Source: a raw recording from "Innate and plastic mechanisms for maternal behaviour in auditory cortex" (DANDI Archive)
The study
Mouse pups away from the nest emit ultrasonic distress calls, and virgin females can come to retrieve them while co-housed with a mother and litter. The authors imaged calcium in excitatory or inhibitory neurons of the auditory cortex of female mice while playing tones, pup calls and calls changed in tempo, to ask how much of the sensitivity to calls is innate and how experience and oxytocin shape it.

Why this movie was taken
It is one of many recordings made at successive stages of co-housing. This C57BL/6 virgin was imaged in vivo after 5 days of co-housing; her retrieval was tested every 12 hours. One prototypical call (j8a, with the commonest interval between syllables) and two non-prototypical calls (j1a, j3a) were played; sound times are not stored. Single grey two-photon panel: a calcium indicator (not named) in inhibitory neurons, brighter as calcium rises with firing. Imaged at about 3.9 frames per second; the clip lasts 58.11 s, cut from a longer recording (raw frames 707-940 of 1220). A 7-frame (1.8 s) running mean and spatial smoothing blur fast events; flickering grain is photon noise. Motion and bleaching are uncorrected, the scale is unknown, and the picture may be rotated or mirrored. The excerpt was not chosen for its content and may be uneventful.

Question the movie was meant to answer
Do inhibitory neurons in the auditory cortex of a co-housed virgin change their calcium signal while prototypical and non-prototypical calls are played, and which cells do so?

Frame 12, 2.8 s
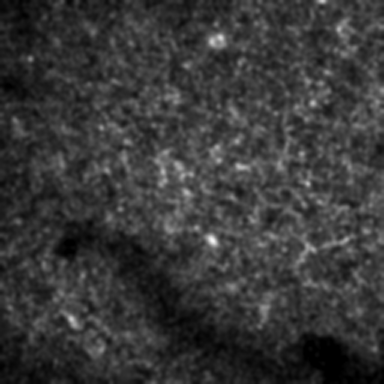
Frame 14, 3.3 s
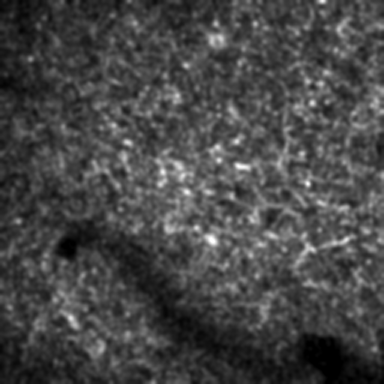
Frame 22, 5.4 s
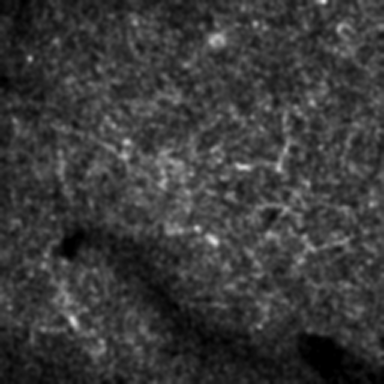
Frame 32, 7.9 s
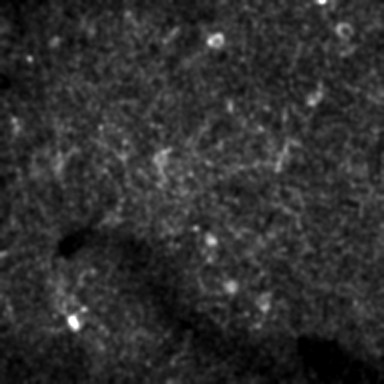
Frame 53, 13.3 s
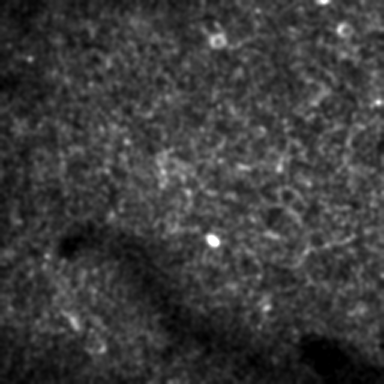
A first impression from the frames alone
Six shared rises about 10.2 s apart run large, large, weak, large, large, weak: a possible three-step cycle matching three calls. Seen: the inhibitory neuropil brightens near 4, 14, 24, 34, 45 and 55 s, and the third and sixth rises are the smallest and reach their peaks gradually. The background lists three calls, which the notes do not connect to this pattern. Inference: if the calls play in a fixed order, one call may drive the inhibitory network less, which is the comparison the movie was made for. At about 3.9 frames per second, 10.2 s is about 40 frames, so the 1220-frame source holds roughly 30 cycles, a number that could be split equally among three calls. The evidence is thin: if ranks were random, the two weakest of six events would fall three steps apart in one time in five. Arousal, adaptation, depth shifts (clearest at events 5 and 6) and a shuffled call order are all open. Another recording with prototypical calls only also missed some cycles, so size can vary without a change of call.

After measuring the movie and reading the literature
Every third sound slot weakly drives inhibitory network
In one field of one mouse's auditory cortex, the fine processes of inhibitory neurons brighten on a 10.2-second clock, and in both of two short recordings the two responses in the same every-third slot are the weakest, which could mean that one of three sounds in a fixed order drives them less, although the order of the sounds is not known.

Not testable here: which call was played when. There is no playback log, the full recordings are not supplied, and the source paper could not be opened. Everything about calls is inference.

What is seen: inhibitory neurons fill the neuropil with fine processes, so field-wide brightening reports their summed calcium. In this co-housed virgin it brightens six times, 10.24 s apart, close to multiples of 40 raw frames. A second recording of the same field (911) has the same clock at the same phase, as playback triggered with the microscope would give. The rise scales with each pixel's brightness, so it is not stray light.

The first reader's pattern is there. Peaks are 0.97, 0.74, 0.38, 0.93, 0.70, 0.43, weakest pair the same in 36 of 36 blocks. In 911, slots 17 and 20 are missing (0.09, 0.04 against 0.63-0.73). Counted from the start of each recording this is the same every-third slot: 4 of 4 such slots, 2 of 2 recordings, one field of one mouse. Joint exact p is 0.013 for four of five measures and 0.027 for the fifth, the statistic being chosen after the fact. Two call movies could not be read and one tone movie shows no period of three.

Against it: by slope, the main movie's weak pair is T20 and T22, because T22 starts rising before its slot. The main movie's three levels do not repeat in 911, where slots 0 and 1 are alike. Spatial maps do not tell slots apart. After local subtraction only 47 of 150 small features in main keep the pattern, 112 of 150 in 911. Off-clock rises occur in both.

The prototype reading is cut back most. Only prototypical calls were played in 911, yet it shows the weak slot more strongly; and two of main's three calls are non-prototypical while one slot is weak. If order is fixed, size follows the single sound, or its loudness, not its class.

The chief rivals are chance and depression. Activity before a slot does not separate weak from strong, and slot 19 is large straight after a large slot 18, but response sizes do anticorrelate with the one before (-0.29, -0.60), so longer memory is open. Averaging cannot make a 30 s pattern; cutting a lucky six slots could.

Unequal inhibitory call tuning is the paper's own topic by its abstract, and stimulus-driven neuropil, more reliable than somata, is known (PMC5519560). A new case of a known kind, to be settled by all 30 or so slots and the playback order.

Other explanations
1. Chance or slow state change in response size: about 17%. For: six slots per movie, off-clock rises in both movies, post hoc statistic. Against: same slot in the second recording, p 0.013-0.027. 2. Use-dependent depression giving two large responses then a failure, counted from the first sound: about 14%. For: would put failures in the same slot in both files; lag-1 correlation of response size is negative (-0.29 main, -0.60 in 911). Against: mean activity in the 30 frames before a slot is alike before weak T20, T23 (0.06, 0.06) and strong T21, T22 (0.05, 0.07) in main, and 0.04, 0.05 before weak T17, T20 against 0.02 before strong T21 in 911; T19 is large directly after large T18 in both; the network rises at 698-703, 18-23 frames after failed T17 (unless that is a delayed response). A two-step memory is not excluded. 3. Depth or lateral motion, or arousal: about 4%. For: shifts of about 1 px at T22, T23 and cell bodies fading at some events. Against: no shift at T18, T21, no correlation. Focus was not measured separately. 4. Quiet or blank third sound: a sub-case of the best explanation, open; loudness and spectrum unknown. 5. Processing: the 7-frame mean widens and delays-symmetrises events but cannot make a 120-frame pattern, and 911 used 5 frames; fixed contrast preserves order; excerpting to six slots could select a lucky run, which only the full files can settle.

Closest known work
Nearest opened: PMC5519560, mouse visual cortex: neuropil is strongly stimulus-driven, more reliable than nearby cell bodies, and carries stimulus information. Same: bulk neuropil reports the stimulus more reliably than somata. Differs: vision, not an inhibitory-only label, known stimulus order. Left as new: only a possible unequal inhibitory neuropil response across pup-call slots, in one field. PMC8387235 (opened): auditory cortex call responses in co-housed virgins rise before retrieval, by photometry and single units; no inhibitory imaging in the passages read. PMC13321355 (opened): cites Schiavo 2020 for rebalanced excitatory and inhibitory call responses; own data are c-Fos, no time course. Source paper PMC7677212: not openable, abstract only. Cohen & Mizrahi 2015, PMC6795264: attempted, not openable. PMC11538960 and PMC10749876: abstracts only, vocalisation tuning and sound-context effects.

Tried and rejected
Prototype against non-prototype as cause: not supported (911 has the same weak slot, weaker). First reader's control, no three-step pattern with one call type: fails as stated; the record lists four prototypes, so 911 may hold three calls (inference, its session name is not given). Repeatable three-level order: seen in main only, dropped as a general claim. Spatial fingerprint of each call: not found. Cell bodies: the brightest (x212 y240, x214 y40, x265 y306, x74 y322) follow their own time courses; two thin processes (x242 y167, x101 y348) follow the clock and are small at T20 and T23. Added light: rejected by multiplicative rise, replacing a weaker check on clipped pixels. One-step adaptation: pre-slot activity does not separate weak from strong. Assigning slot 2 to j3a: not done, first sound may be at raw frame 0 or 40.

